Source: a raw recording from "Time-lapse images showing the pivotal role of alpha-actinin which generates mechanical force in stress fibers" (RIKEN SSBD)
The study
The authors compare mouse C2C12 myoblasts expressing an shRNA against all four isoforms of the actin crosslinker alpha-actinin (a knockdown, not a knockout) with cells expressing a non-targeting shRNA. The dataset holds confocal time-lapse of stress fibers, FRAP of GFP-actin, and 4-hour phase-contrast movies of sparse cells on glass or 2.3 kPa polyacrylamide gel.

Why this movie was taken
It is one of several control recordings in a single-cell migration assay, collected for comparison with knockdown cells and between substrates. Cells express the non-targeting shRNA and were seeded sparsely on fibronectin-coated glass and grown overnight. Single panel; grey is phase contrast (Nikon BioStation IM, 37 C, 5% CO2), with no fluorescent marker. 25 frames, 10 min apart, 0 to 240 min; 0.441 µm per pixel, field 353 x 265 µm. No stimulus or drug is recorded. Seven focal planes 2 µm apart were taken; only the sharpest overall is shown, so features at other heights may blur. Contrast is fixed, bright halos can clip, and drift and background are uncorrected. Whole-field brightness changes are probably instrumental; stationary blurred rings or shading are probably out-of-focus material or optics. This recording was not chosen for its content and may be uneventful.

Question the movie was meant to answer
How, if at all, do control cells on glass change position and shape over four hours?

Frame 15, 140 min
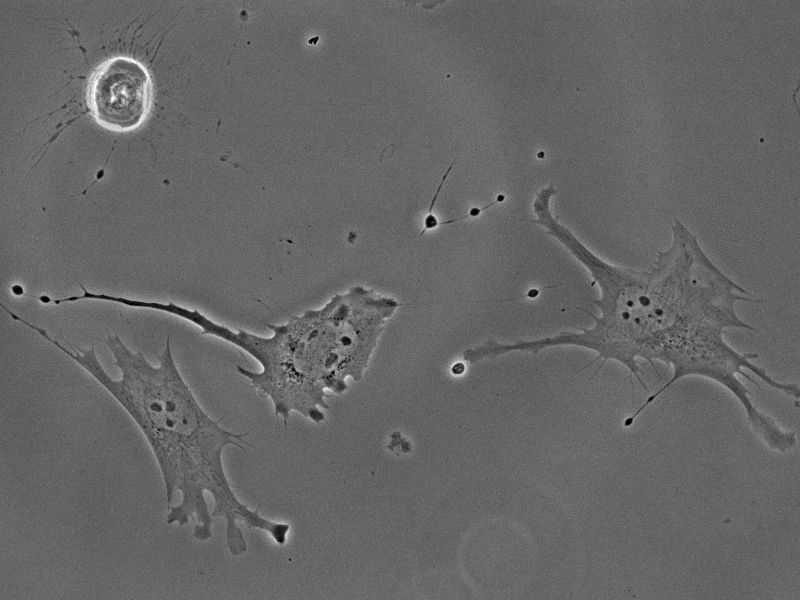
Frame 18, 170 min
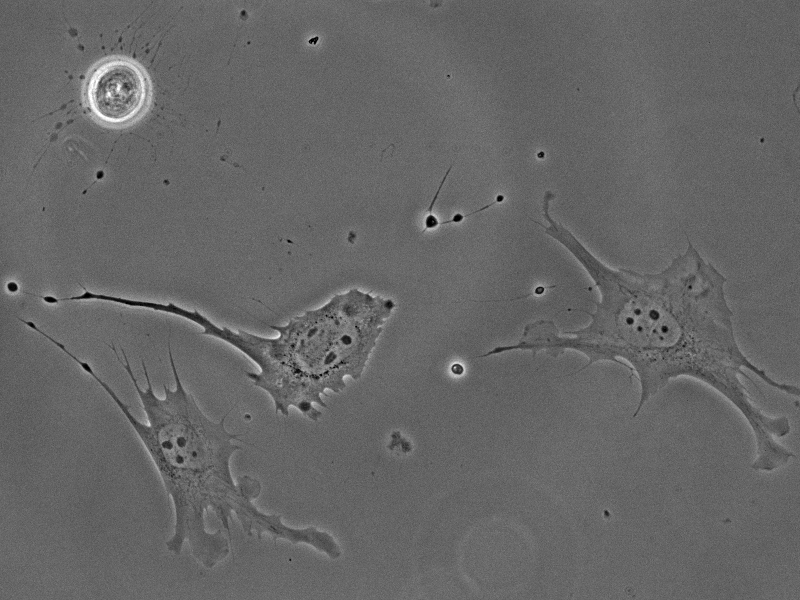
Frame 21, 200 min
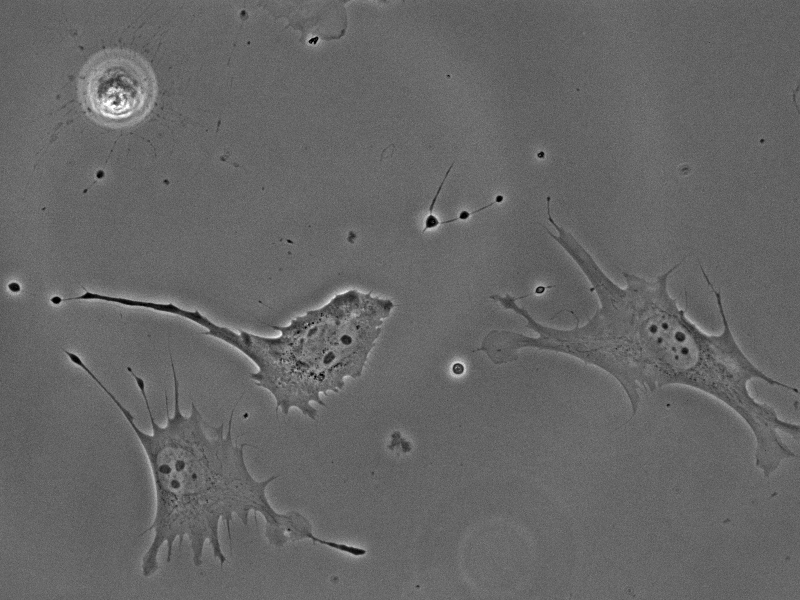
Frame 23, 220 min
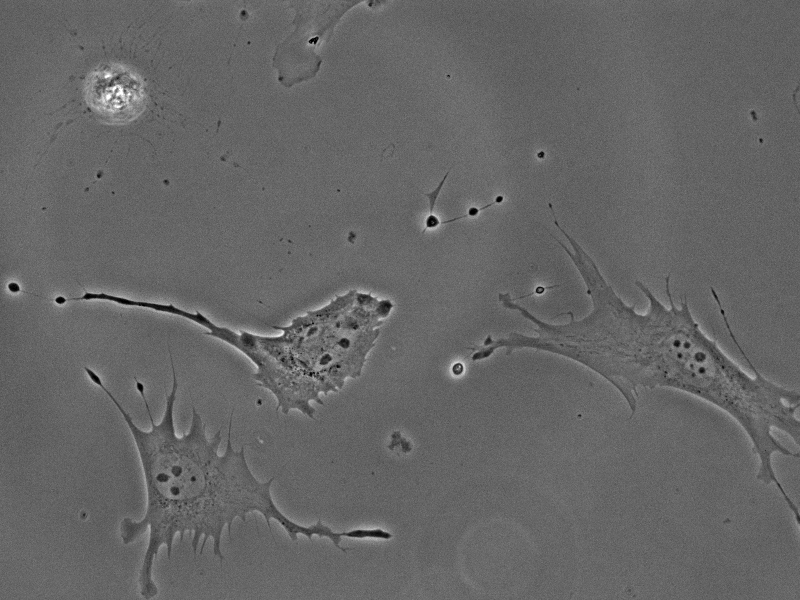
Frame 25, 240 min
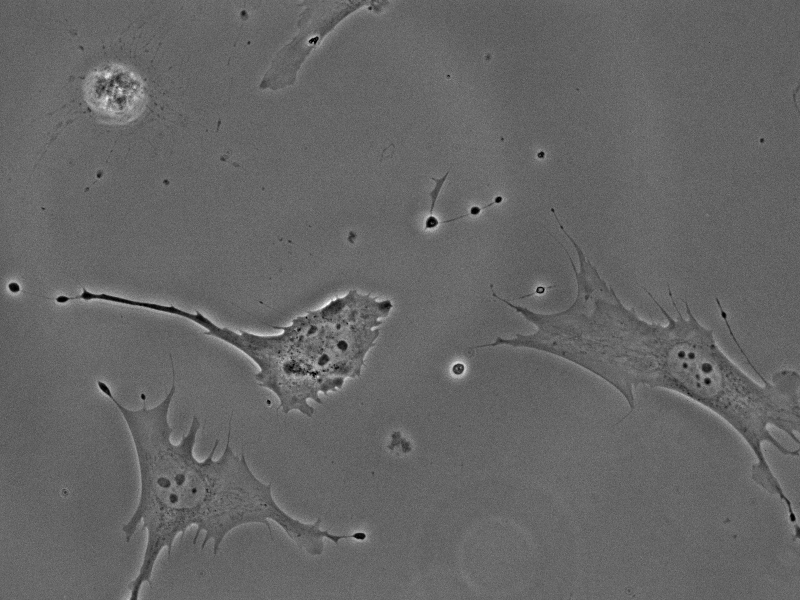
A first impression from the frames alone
A nucleus-free remnant opens a flat sheet after more than three hours as a bare thread. Seen: the upper branch is a thin straight thread from 0 to 200 min. At 210 min it widens into a small flat triangle beside the apex bead, enlarges by 220-230 and carries a fine spike at 240. No cell visibly touches it. Established: deliberately made cytoplasts and lamellar fragments can spread and crawl without a nucleus. Inference: this remnant may have kept working actin, membrane reserve and adhesion, and restarted protrusion long after being left behind. The long delay is the unusual part, because remnants are normally assumed to be passive. A passive alternative is that the strand lost tension and bead contents flowed into a flat membrane.

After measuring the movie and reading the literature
A left-behind cell scrap spreads again, probably nucleus-free
A small thread-and-bead scrap left on the glass with no cell visibly attached put out a flat, spiky sheet after at least 210 minutes, something only one of five long-detached scraps did here; whether it was active protrusion or passive outflow could not be tested.

What was not tested comes first. These are phase-contrast frames 10 min apart, with no actin, membrane or DNA label and no inhibitor. They can show that a cell scrap changed shape, not why. The primary paper could not be read.

Crawling cells leave pieces of their trailing processes on the substrate. In this control movie one piece, three beads joined by threads, already lies apart at time zero. At 210 min a flat grey triangle appears on its upper thread, grows through 240 min and gains a second sideways spike. Dark area off the strand axis is 0-4 px at 180-200 min and 63-81 px at 220-240 min, about 16 um2 at the end. The early baseline reached 21-31 px because the strand shifts against the fixed axis, so the first sheet frame rests on shape and extent. Neighbouring beads keep their appearance, so debris, refocusing or choice of focal plane probably did not make it, though the other six planes cannot be examined.

The 'bare thread until then' part does not hold well. A nub at 70-80 min and a thickening at 120-130 min are visible, though weak in the numbers. The middle bead shuttles about 5 um per frame, and the distance between end beads shrinks by 4.3 um. When the piece separated is unknown; at least 210 min before the sheet.

Active protrusion is my preferred reading, at about 65%, because the sheet pushes sideways and ends in pinned spikes. Passive outflow from a slackening strand stands at about 25%. Shortening favours it. Bead size does not decide: one threshold shows a small fall with the sheet, a stricter one shows most of the fall an hour earlier.

Counts are against generality. Of five remnants judged detached at the start, one opened a sheet, the one reported; the rest shuttled, merged, rounded or collapsed. In one of five other movies, a knockdown, a freshly severed process formed sheets in changing places in three of three frames after separation. That supports protrusion without a cell, but not the long delay.

Spreading without a nucleus is known: reseeded cytoplasts spread on fibronectin within 3-5 h (the nearest paper opened). Beaded stranded fibers are known as migrasomes and retractosomes. What remains new is one naturally left tail remnant re-spreading late, in a search of open papers only. Older work on tiny fibroblast fragments, recalled but not retrieved, may cover it. I score it a modest new case of a known kind.

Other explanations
1. Passive slackening and wetting: the strand loses tension and existing contents flatten onto the glass. For: the remnant shortens slowly; the apex bead is slightly smaller at 220-240 min. Against: outward pinned spikes, a new one at 240 min; bead-size timing is not clean. About 25%; not separable from active protrusion at 10-min intervals without an actin marker.
2. Hidden fine connection to a living cell. For: phase contrast misses very thin threads; one focal plane kept. Against: none seen at strong contrast that does show other faint threads; the branch tip faces empty substrate. About 6%.
3. Focus, plane choice, drift or debris. For: one of seven planes is kept per time point, drift checks partly failed, debris contaminated some frames. Against: shape grows over four successive frames while adjacent beads keep their appearance. About 2%.
4. Dying remnant losing integrity. For: other remnants round up or collapse. Against: this one becomes flat and spiky, not round and bright. About 2%.

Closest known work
Nearest opened: PMC7500557. Enucleated cells (cytochalasin D, centrifugation), reseeded on fibronectin, spread in 3-5 h. Same: spreading on fibronectin without a nucleus. Differs: whole, deliberately made cytoplasts. Left as new: only that one naturally left, beaded tail remnant did so, at least 210 min after detachment.
PMC11473597 (opened): migrasomes of about 2 um form over hours at forks or ends of retraction fibers, retractosomes as beads on broken fibers. Same: beaded stranded fibers. Differs: no re-spreading in the passages read.
PMC5206284 (not opened, abstract): model of lamellipodial fragments switching between still and moving states. Differs: theory, crawling sheets.
PMC4552846 (not opened, abstract): microneedle-cut anucleate Dictyostelium fragments and leukocyte fragments bleb. Differs: cut, blebs.
From memory, not retrieved (a lead only): Albrecht-Buehler 1980, autonomous ruffling and filopodia in tiny human fibroblast fragments. If as recalled, it leaves little new. Searches 17, 24, 26, 28-30 and 34, of openly licensed papers only, found no description of a spontaneously stranded remnant re-spreading.

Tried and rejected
Total dark area as sheet measure: weak. Off-axis value at 40 min: debris. Registration and debris centroids for drift: failed on several patches; bead-to-bead separation used instead. Apex bead as feeder of the sheet: not secured, two thresholds disagree on timing. Earlier nubs as firm earlier bouts: visible but weak numerically. Lower strand in other6 as a repeat: runs off-field, may belong to a cell. Strands in other5: attached. Right-hand remnant of the main movie: early faint thread to the middle cell, not counted. Control-knockdown comparison: too few remnants. Not run: Arp2/3 or myosin inhibition, actin or DNA labels, faster frames, the other six focal planes; none is available here.

